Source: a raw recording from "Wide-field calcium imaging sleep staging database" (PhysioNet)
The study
A collection of widefield GCaMP recordings from 12 mice at 16.81 Hz, in 10 s epochs scored by the authors as wake, NREM, REM or artefact; the title indicates it was made for sleep staging.

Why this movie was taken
It is one recording of many, from mouse Ms2. This minute was picked to hold a change of state if there was one, not for what the images show, so it may be uneventful. Authors' scores: 0-10 s awake, 10-30 s NREM sleep, 30-60 s awake. A single view shows the whole dorsal cortex, front apparently up, black outside the brain. Grey level reports the processed GCaMP (calcium) signal: mid-grey baseline, white +1.4%, black -1.4%, one contrast throughout. Single cells are not resolved. The whole-brain mean appears to have been removed, so shared slow waves are hidden and regions can look opposed. The 504 frames cover 0-60 s (about 0.12 s each), each the mean of 2, enlarged 4-fold. No stimulus is mentioned; scale, exact genotype and GCaMP version are not given.

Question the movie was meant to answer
How is the relative calcium signal distributed across the dorsal cortex over this minute, and does its pattern or timing differ between epochs scored awake and NREM sleep?

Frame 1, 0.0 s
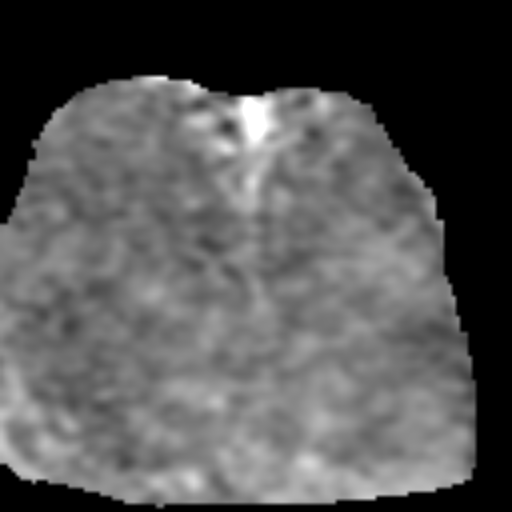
The dorsal cortex of mouse Ms2 lies in one view, its hemispheres meeting at the midline: frontal and motor areas toward the nose, somatosensory areas at the middle and sides, retrosplenial cortex along the posterior midline and visual cortex flanking it. When neurons fire, calcium enters them and GCaMP brightens, so each patch pools the spiking and synaptic drive of many cells and their processes. In other work, wakefulness keeps cortical neurons depolarised and firing irregularly under cholinergic and noradrenergic drive, whereas in NREM sleep that drive falls and thalamocortical networks alternate between active and silent periods, producing slow waves. The recording asks whether regional calcium patterns differ between these states; with the whole-brain mean apparently removed, it can show only activity that regions do not share.

The cortex is now in an epoch scored awake, and no area dominates: most of both hemispheres sits near baseline in a fine mottle, with the posterior margin modestly higher, so no large regional wave is under way. The strong signal at the frontal midline tapers back between the hemispheres and branches like the large surface veins, so it probably reflects blood or movement more than local firing. One frame cannot confirm wakefulness.

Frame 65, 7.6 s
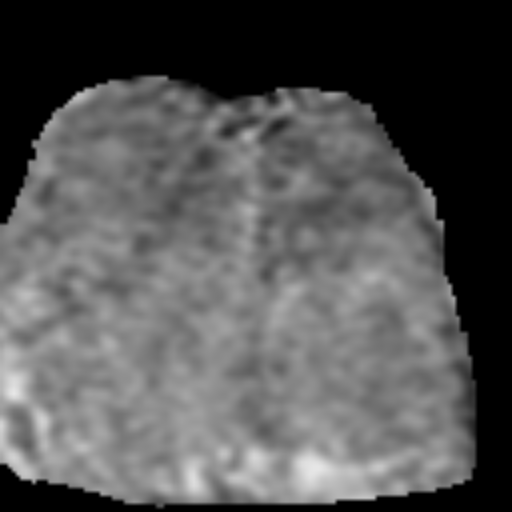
The awake cortex shifts its regional balance every second or two and settles into no lasting pattern. Frontal-motor cortex rises in both hemispheres at about 1.5 s; on one side the rise concentrates in medial sensorimotor cortex, probably near the forelimb area, and stays about 0.45% up until 2.5 s with little in the partner. By 3.8 s frontal-motor cortex has become low on both sides, more on the side that was active, while medial somatosensory-parietal cortex is raised, mainly in the opposite hemisphere. That contrast has faded by 5.1 s, and a sharper frontal drop of about 0.45% in both hemispheres at 6.8 s is easing by 7.6 s. Frontal areas linked through the corpus callosum and shared thalamic input could fall together in this way, and posture or whisking might drive the shifts, but no behaviour is shown. With the mean removed, low frontal signal need not mean that neurons there fell silent.

The frontal midline signal has collapsed by about 1.5 s and later breaks into adjoining high and low spots, which strengthens the vessel or movement reading. The posterior margin's patches keep their places, so they too may be partly vascular.

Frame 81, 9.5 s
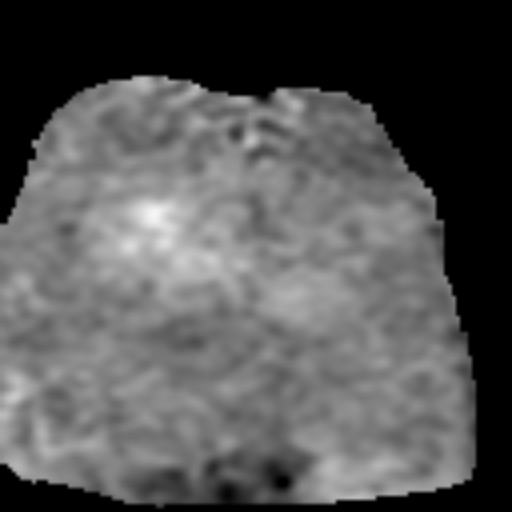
The awake cortex now builds a second sensorimotor rise, stronger than the one near 2 s. Frontal-motor cortex has lost its deficit by about 8.2 s; from about 8.6 s, sensorimotor cortex starts to rise in both hemispheres and is clearly raised on both sides by 8.9 s. One side then strengthens into a focus of about 0.8% by 9.5 s, in the same place as the earlier rise and probably around the forelimb area, while its partner weakens. The partner is about half as strong and lies further back, so the two patches are not exact mirror areas. Growth over nearly a second suggests sustained or repeated firing, with callosal or shared thalamic input engaging both sides. A limb movement could favour one hemisphere, and recurrence at one focus suits a habitual action, but a local slow wave in a drowsy mouse is also possible, since NREM scoring begins at 10 s; neither behaviour nor EEG is shown here to decide.

The posterior midline turns low over the same second, while one lateral flank stays raised. Retrosplenial activity may have dropped relative to the mean, but the sharp dark spots near large veins favour blood or movement.

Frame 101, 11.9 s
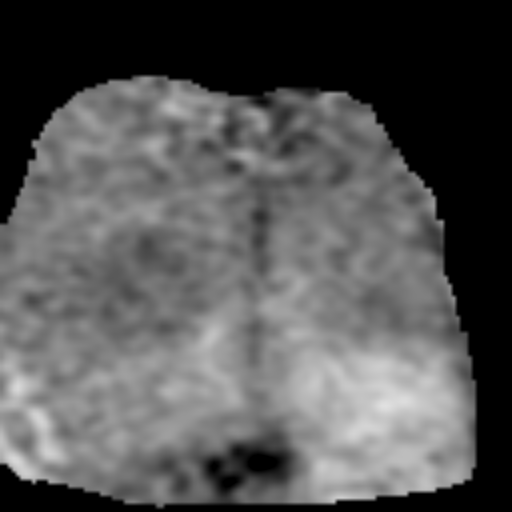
Activity relative to the cortical mean passes from sensorimotor to posterior cortex as the scoring changes to NREM. The sensorimotor rise is still strong at 9.9 s, dips at about 10.3 s, recovers by 10.6 s and then fades to baseline by 11.5 s, so it lasted nearly three seconds and ended gradually, as if repeated firing waned rather than stopping at once. By 11.9 s the same area is below baseline. Visual and neighbouring parietal cortex is faintly raised from about 10.1 s, then strongly in one hemisphere by 11.9 s, with its partner weaker and medial visual cortex raised on both sides. Posterior thalamocortical circuits could be firing more as arousal drive falls, but mean removal can exaggerate the see-saw, and no wavefront visibly crosses between the areas. One exchange cannot identify sleep.

The midline darkens in a narrow line from about 10.1 s, and the posterior midline, falling since about 9 s, is lowest near 11 s. Blood in the sagittal sinus absorbs light, and blood volume rises in NREM sleep in head-fixed mice (PMC7758068), but this change began before NREM was scored, so blood drawn by the sensorimotor activity, or movement, is at least as likely.

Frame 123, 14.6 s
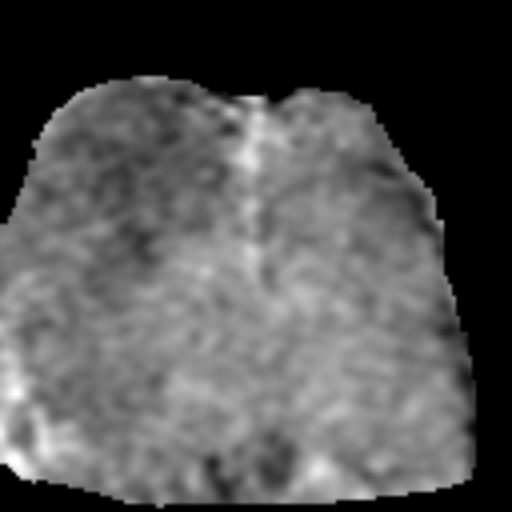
Visual and neighbouring parietal cortex holds its raised activity for nearly two seconds, then lets part of it go in steps. The rise softens at 12.5 s, returns by 13.0 s and is still clear at 13.9 s, stronger in the same hemisphere throughout. That is long for one slow wave; repeated bursts or sustained firing in thalamocortical circuits would fit better. Sensorimotor cortex is low in one hemisphere from about 12 s and in both from about 12.8 to 14.2 s, perhaps through reduced firing, though mean removal could deepen the contrast.

By 14.6 s visual cortex has weakened but stays about 0.2-0.3% above baseline on the stronger side and near the midline, while the deficit has moved forward into frontal-motor cortex, deeper in one hemisphere. The front-low, back-high balance therefore persists even as its parts change. The midline has changed from dark to bright with a thin dark companion, while one lateral margin darkens opposite a bright one, which favours sideways brain movement over a change in sinus blood volume. A twitch or brief arousal could cause it, but neither is shown. The posterior midline deficit eases gradually.

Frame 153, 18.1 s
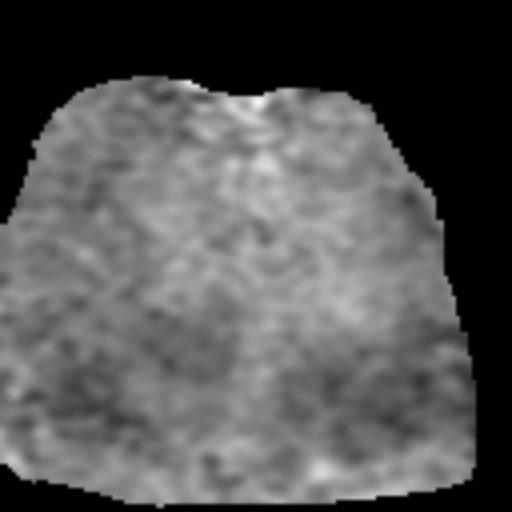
The cortex ends a long front-low, back-high phase and reverses its balance within about two seconds, all inside the epoch scored NREM. By 15.4-15.8 s frontal-motor cortex is low in both hemispheres, while medial somatosensory and parietal cortex is raised on both sides and visual cortex strengthens again on one. Most of the contrast collapses by 16.3 s, about five seconds after it formed, with medial sensorimotor cortex on one side briefly low; visual and lateral parietal cortex then falls in both hemispheres, leaving central and frontal areas slightly higher at 18.1 s. Regional networks firing and quietening through shared thalamic or callosal input could produce such paired swings. Awake cortex tipped the same way near 0.5, 3.9 and 6.8 s, but only for about a second each time, so the pattern is shared and the duration is what differs so far; one phase cannot make that a sleep signature, and mean removal may exaggerate it.

The midline's bright-dark pairing returns at 16.3-16.9 s, then fades, again fitting small brain movement. The posterior midline deficit is gone by about 17.3 s.

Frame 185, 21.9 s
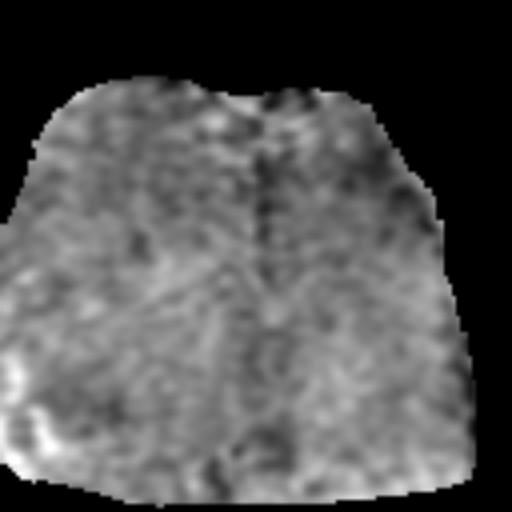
Sensorimotor cortex of both hemispheres becomes more active than its surroundings for about two seconds, all within NREM scoring. One side leads: its patch, the more posterior of the two, is strong by 18.3 s, and the other matches it by 18.7 s, while visual cortex remains relatively low. The leading side has largely faded by 19.1 s; its partner keeps its activity and extends into frontal cortex at 19.4 s, and medial sensorimotor cortex of the first side partly recovers before both subside near 20.3 s. Callosal or shared thalamic input could engage the second side a few tenths of a second after the first, with local circuits sustaining it longer. A sleep slow wave is possible, but the awake rise near 9 s also involved both sides unequally. The contrast stays weak through 21 s; by 21.9 s frontal cortex is relatively low, especially laterally on one side, and posterior cortex there is slightly raised.

The frontal midline darkens from 19.4 s, most by about 21 s, without a steady bright companion, reviving the sinus blood-volume explanation I had set aside at 14.6 s. Yet one posterolateral margin stays bright opposite a dark one, so slow sideways drift may contribute.

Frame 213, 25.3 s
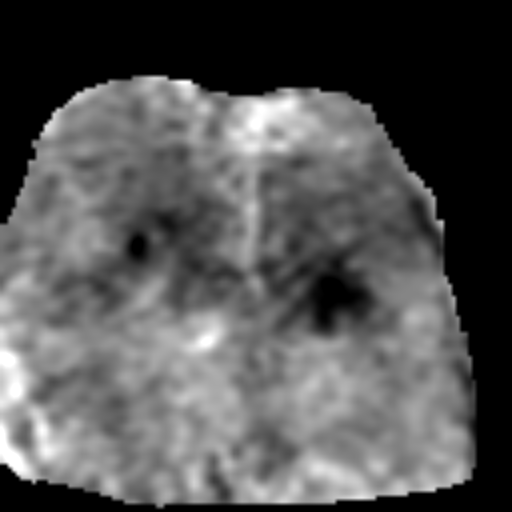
Cortex in the NREM-scored epoch again splits front from back, and this time the sensorimotor deficit keeps deepening. Frontal-motor and sensorimotor areas fall first in one hemisphere, by 22.1 s, then in both by 22.6 s, while parietal and visual cortex rises, clearly by 23.0 s. This repeats the long front-low balance of about 12-16 s, so it looks like a recurring network pattern, probably posterior thalamocortical circuits firing more than frontal ones, though mean removal may deepen the difference.

The front does not recover when visual activity weakens at 24.7 s. Sensorimotor cortex of both hemispheres, already about 0.3-0.5% low, darkens further together and reaches about 0.7-0.8% below the mean by 25.3 s. Each side has a darker core: one around the forelimb focus active near 9.5 s, the other further back in somatosensory-parietal cortex, low by more than 1%. Repeated silent periods of NREM sleep or reduced drive could do this, but the cores' sharp edges leave vessel or movement effects possible.

The frontal midline brightens from 23.9 s, and its dark line is bright by 25.3 s. The missing dark companion weakens simple sideways movement; sinus blood volume may have fallen, perhaps with brief arousal, which is not shown.

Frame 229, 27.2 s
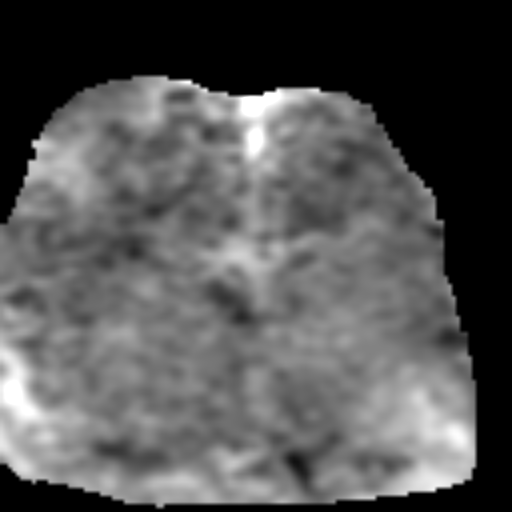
Sensorimotor cortex holds its low activity in both hemispheres for about another half second, then recovers together. Both sides are at their lowest from 25.3 to 25.9 s, and parietal and visual cortex behind stays slightly raised. Both then fade in place from about 26.0 s, stepwise, and are nearly level by 27.1 s. That shared timing fits callosally or thalamically coupled networks resuming firing. Sensorimotor cortex has by then been below the mean for nearly five seconds, about as long as the front-low phase of 12-16 s. This is far longer than one NREM silent period, so a slow fall in average firing, or many silences in succession, seems likelier, and mean removal could deepen it.

By 27.2 s one posterolateral visual area is raised. At the same moment a bright midline patch appears beside a dark one, with dark spots near the posterior margin. Such an abrupt change, within one or two tenths of a second, probably reflects slight brain movement, perhaps a twitch or brief arousal, although scoring remains NREM. The frontal midline stays bright.

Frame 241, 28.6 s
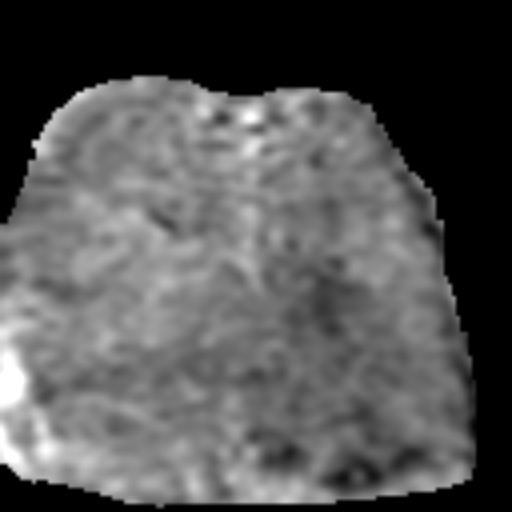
Frontal-motor cortex, already low for about five seconds, deepens its deficit briefly as sensorimotor cortex behind it recovers, still within NREM scoring. Both hemispheres have darkened further by 27.4 s, more deeply and laterally on one side. Lateral somatosensory cortex becomes clearly raised on both sides by 27.7-27.9 s, with parietal cortex raised mainly on one, as the posterolateral visual rise fades. The last fall takes about a quarter second, but the front recovers over roughly 0.7-1 s, near-level first on the side that was deeper. A brief frontal silent period followed by uneven resumption of firing could do this, added to the slower deficit; mean removal could still create part of the contrast. This ends the second long front-low phase of the NREM epoch. By 28.6 s a parietal deficit remains, on one side.

A thin dark streak outlasts the frontal deficit, so it is probably a vessel. The midline's bright patch outlives its dark neighbour, weakening my twitch explanation, but one lateral margin darkens opposite a bright one, so slight sideways displacement remains likely. The frontal midline signal breaks up.

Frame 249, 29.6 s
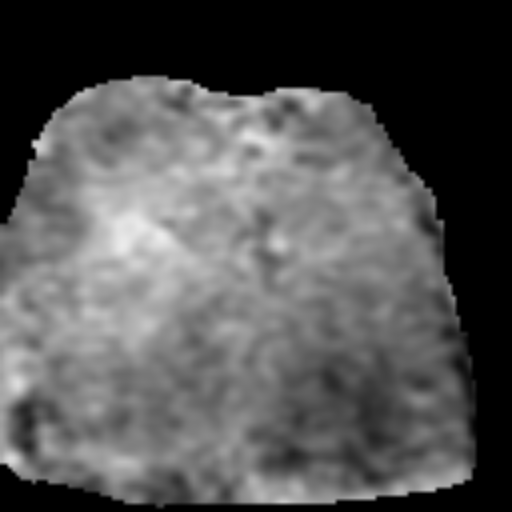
Sensorimotor and frontal-motor cortex of one hemisphere becomes more active over little more than a second, while visual cortex of the opposite hemisphere quietens, just before scoring returns to awake at 30 s. The rise is present at about 28.6 s, clear by 29.2 s and about 0.8% by 29.6 s, around the same probable forelimb focus that rose near 2 and 9.5 s, with almost no partner. Gradual growth fits accumulating spikes, perhaps with a limb movement or early arousal, since a 10 s score cannot time waking. The focus also sat in the core of the long deficit near 25.5 s, so one patch of cortex has swung from strongly low to strongly high in four seconds; its earlier rises began under wake scoring, so the pattern may belong to either state. The remaining parietal deficit first spreads thinly backward, then deepens in visual cortex by 29.5-29.6 s; this could be a moving quiet period, but mean removal may exaggerate the diagonal contrast.

The rise ends sharply beside the thin dark streak, supporting a vessel there. One posterolateral margin collapses from bright to partly dark while the opposite stays dark, so simple sideways displacement no longer explains both.

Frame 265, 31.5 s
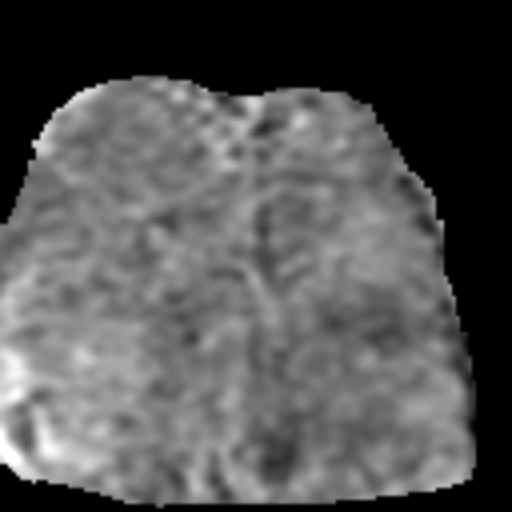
The cortex lets its diagonal imbalance subside over about a second and a half as scoring returns to awake. The sensorimotor rise holds to about 30.1 s, and activity spreads through much of that hemisphere, with medial frontal-motor cortex also at its highest at about 30.0 s, before fading by 30.7-31.3 s. Opposite visual cortex is lowest at about 30.0 s and recovers a little later, half of its deficit lifting by 30.8 s; parietal cortex there stays low longer, and a lateral deficit remains at 31.5 s. Firing in the first network probably waned just before the second recovered, though mean removal links their apparent levels. Flatter regional contrast would suit waking's irregular firing, but a similar lull occurred in NREM scoring near 20.5 s, and a shared activity change would be hidden.

The midline darkens into a narrow line from 30.2 s, and vessel-like branches sharpen around it by 31.5 s. More blood in the sinus could do this, although arterioles usually constrict quickly on waking (PMC7758068), and the adjoining bright strands favour slight movement, perhaps with arousal. A similar line appeared near sleep scoring at 10.4 s, so it does not specifically mark sleep onset.

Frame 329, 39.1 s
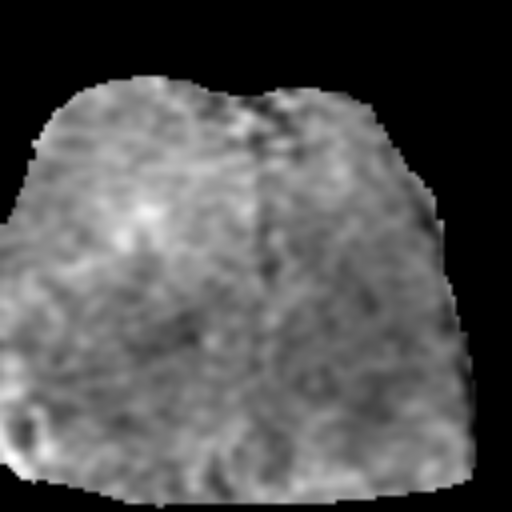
Parietal cortex stays modestly low for much of this awake-scored stretch while sensorimotor areas in front become relatively active. Both sides are involved from the start: parietal cortex is about 0.2-0.3% low in both hemispheres near 31.5 s, while visual cortex briefly returns to or above baseline near 32 s. The parietal deficit deepens to about 0.4-0.5% on both sides at 33.6 s and reaches visual cortex on one side by 34.3 s. A raised lateral frontal-sensorimotor band lies ahead of that side near 36.5 s. From 37.2 s the opposite hemisphere's probable forelimb focus is raised; it dips near 37.8 s, when the parietal deficit also lifts for a moment, then returns with frontal-motor cortex to about 0.7% by 39.1 s. The contrast is thus a series of second-scale pulses rather than one steady state. Waking could drive this through movement or whisking, with motor circuits firing more while posterior drive falls, but no behaviour is shown. Mean removal may deepen the split, and more blood could dim parietal fluorescence if not fully corrected.

The brightest sensorimotor patch at 39.1 s adjoins the suspected vessel, so part of it may be vascular. The midline stays slightly dark, fitting sinus blood or small displacement.

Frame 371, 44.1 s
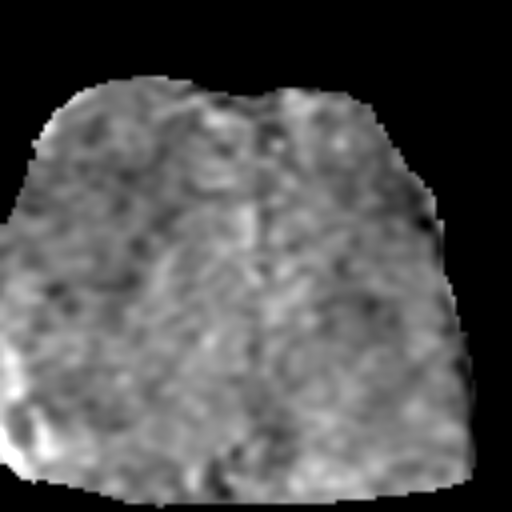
The awake-scored cortex lets its front-back split weaken, then briefly pairs its sensorimotor areas again. Parietal cortex is nearly level by 40.2 s and visual cortex by 41.4 s, while the one-sided sensorimotor rise shrinks without disappearing. The bright sensorimotor patch fades with the cortex around it, making a purely vascular source less likely.

From 41.7 s the opposite sensorimotor area joins, and by 42.0-42.6 s both hemispheres are raised by about 0.4-0.5% while lateral visual cortex is low. The newcomer fades first, by 43.1 s, and the longer-active side follows about 0.4 s later. Callosal or shared thalamic input could recruit the partner, with local circuits sustaining one side slightly longer. Sensorimotor areas also rose together near 18.5 s in NREM scoring, so this does not separate wake from NREM.

By 44.1 s frontal-motor cortex is low on both sides, and sensorimotor cortex is starting to fall in both hemispheres, perhaps through reduced firing. The spotted frontal texture, the midline's bright-dark pairing and a brighter posterolateral margin suggest movement contributes.

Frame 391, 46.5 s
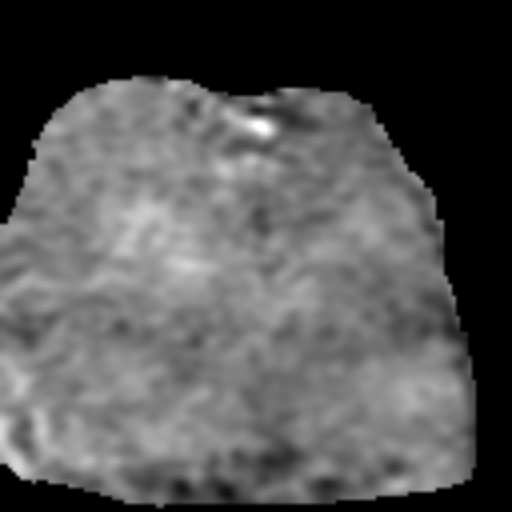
Sensorimotor cortex falls quiet relative to visual cortex in both hemispheres for about a second and a half, then rebounds, all within awake scoring. The two sides fall together from about 43.9 s and are lowest, about 0.5% down, near 45.0 s. As in the NREM deficit near 25.5 s, the darkest cores do not match: one lies at the probable forelimb focus, the other further back in lateral somatosensory-parietal cortex and deeper, at nearly 0.9%. Visual cortex is raised, most on the side of the deeper core. Both sides recover together by 45.8 s, as expected if callosal or shared thalamic input couples them. The pattern therefore occurs in both scored states, but here it lasts less than a third as long as in NREM; brief drowsiness is possible but untested, and mean removal may deepen it.

Medial sensorimotor cortex rises by 46.2 s, then strengthens on the side opposite the deeper core, probably as firing resumes. Lateral visual cortex opposite that rise stays raised throughout, so the two areas are not simply mirror images.

The midline's bright-dark pairing breaks up after 45.0 s, and the bright posterolateral margin fades. Late frontal midline brightening and posterior-margin darkening probably reflect blood or renewed movement.

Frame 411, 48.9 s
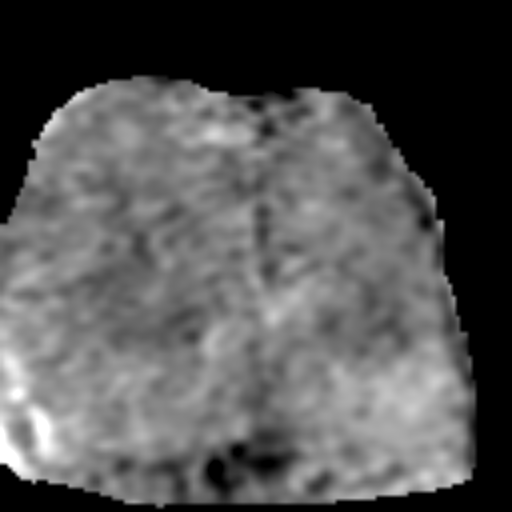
Sensorimotor cortex of one hemisphere carries its rebound forward, then loses it, while lateral visual cortex opposite stays raised, all within awake scoring. From the same probable forelimb focus as earlier rises, activity broadens through frontal-motor cortex by 47.4 s and holds, patchily, to 48.1 s. It drops by 48.5 s, and medial sensorimotor cortex is near baseline by 48.9 s. Roughly two seconds of activity suggests sustained or repeated firing, with local motor connections recruiting the areas ahead; whisking or limb movement could drive it, but none is shown. Opposite visual cortex is clearest at 48.5 s, as the sensorimotor rise fades. Mean removal could add to that late contrast, but both areas were raised together earlier, so they are probably driven partly separately. Lateral parietal cortex between them is low.

The posterior midline falls steeply from about 46.6 s and is lowest, about 1% down, near 48 s, while the line ahead of it darkens too. The same dark confluence followed the sensorimotor rise near 9.5 s, across sleep onset scoring, so it does not mark sleep. Venous blood drawn by the activity, or the same bodily movement, could explain both, although the rises near 30 and 39 s had no such sequel.

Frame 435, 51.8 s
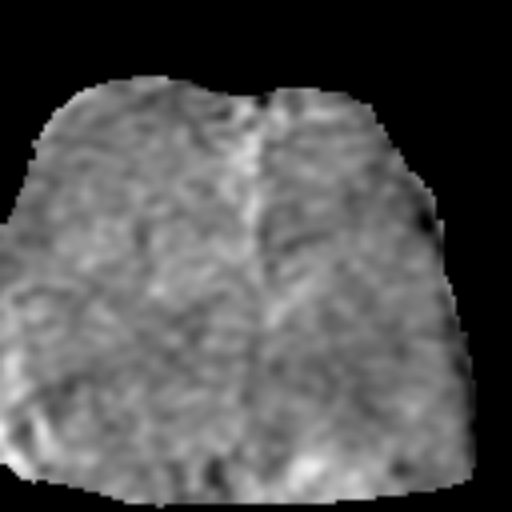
Frontal-motor cortex quietens briefly on both sides, all within awake scoring. The lateral parietal deficit first deepens by 49.7 s, now in both hemispheres and most in the one with raised visual cortex. At 50.1-50.4 s a bright focus straddles the midline. Sensorimotor cortex on either side is not raised with it, and it appears within about a tenth of a second, with a branched shape and in the same place as the midline flash at 27.2 s, so it is probably a vessel or movement effect rather than bilateral firing. It is gone by 50.8 s, when frontal-motor cortex is about 0.4% low on one side, less medially on the other, and the parietal deficit has lifted. The front partly recovers by 51.3 s and is near level by 51.8 s, as visual activity fades. A short drop in frontal firing could explain this, but the flash just before it makes a twitch or postural shift, with its neural and optical effects together, equally plausible. It resembles the dip near 27.4 s in NREM scoring, which also followed a midline flash, so it does not mark sleep, and mean removal may deepen it.

The darkest frontal spots lie near the suspected vessel. The posterior midline is back near baseline, and the frontal midline gains a bright companion by 49.4-49.9 s and is mainly bright by 51.8 s, favouring displacement.

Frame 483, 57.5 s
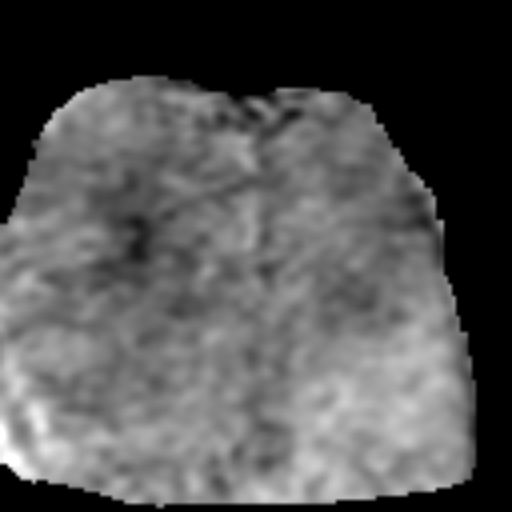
The awake-scored cortex completes a slow front-to-back reversal over about five seconds. Frontal-motor cortex is raised on one side by 52.7 s and on both by 53.3-53.9 s, as parietal and visual cortex falls, most laterally in one hemisphere. Frontal-motor activity then declines while medial sensorimotor cortex keeps rising on both sides, so that by 55.1 s the front is back to the mean and sensorimotor cortex is at its strongest, about a second after the front. This order suits backward spread through motor-somatosensory connections, though separate drives to the two areas could also produce it. The sensorimotor rise collapses within about half a second, by 55.7 s. Lateral somatosensory-parietal cortex is then low, most clearly on one side, and by 57.5 s visual-parietal cortex is broadly raised in that hemisphere while frontal-sensorimotor cortex opposite is low. Firing probably shifts between regional networks, with mean removal sharpening the see-saw; similar swings in NREM scoring mean this does not mark waking.

The darkest spot at 57.5 s sits at the suspected vessel. The frontal midline darkens during the frontal rise, as near 47 s, but the line was also dark at 21-24 s when the front was low, so activity-linked blood is not established, and the later bright-dark pairing again suggests displacement.

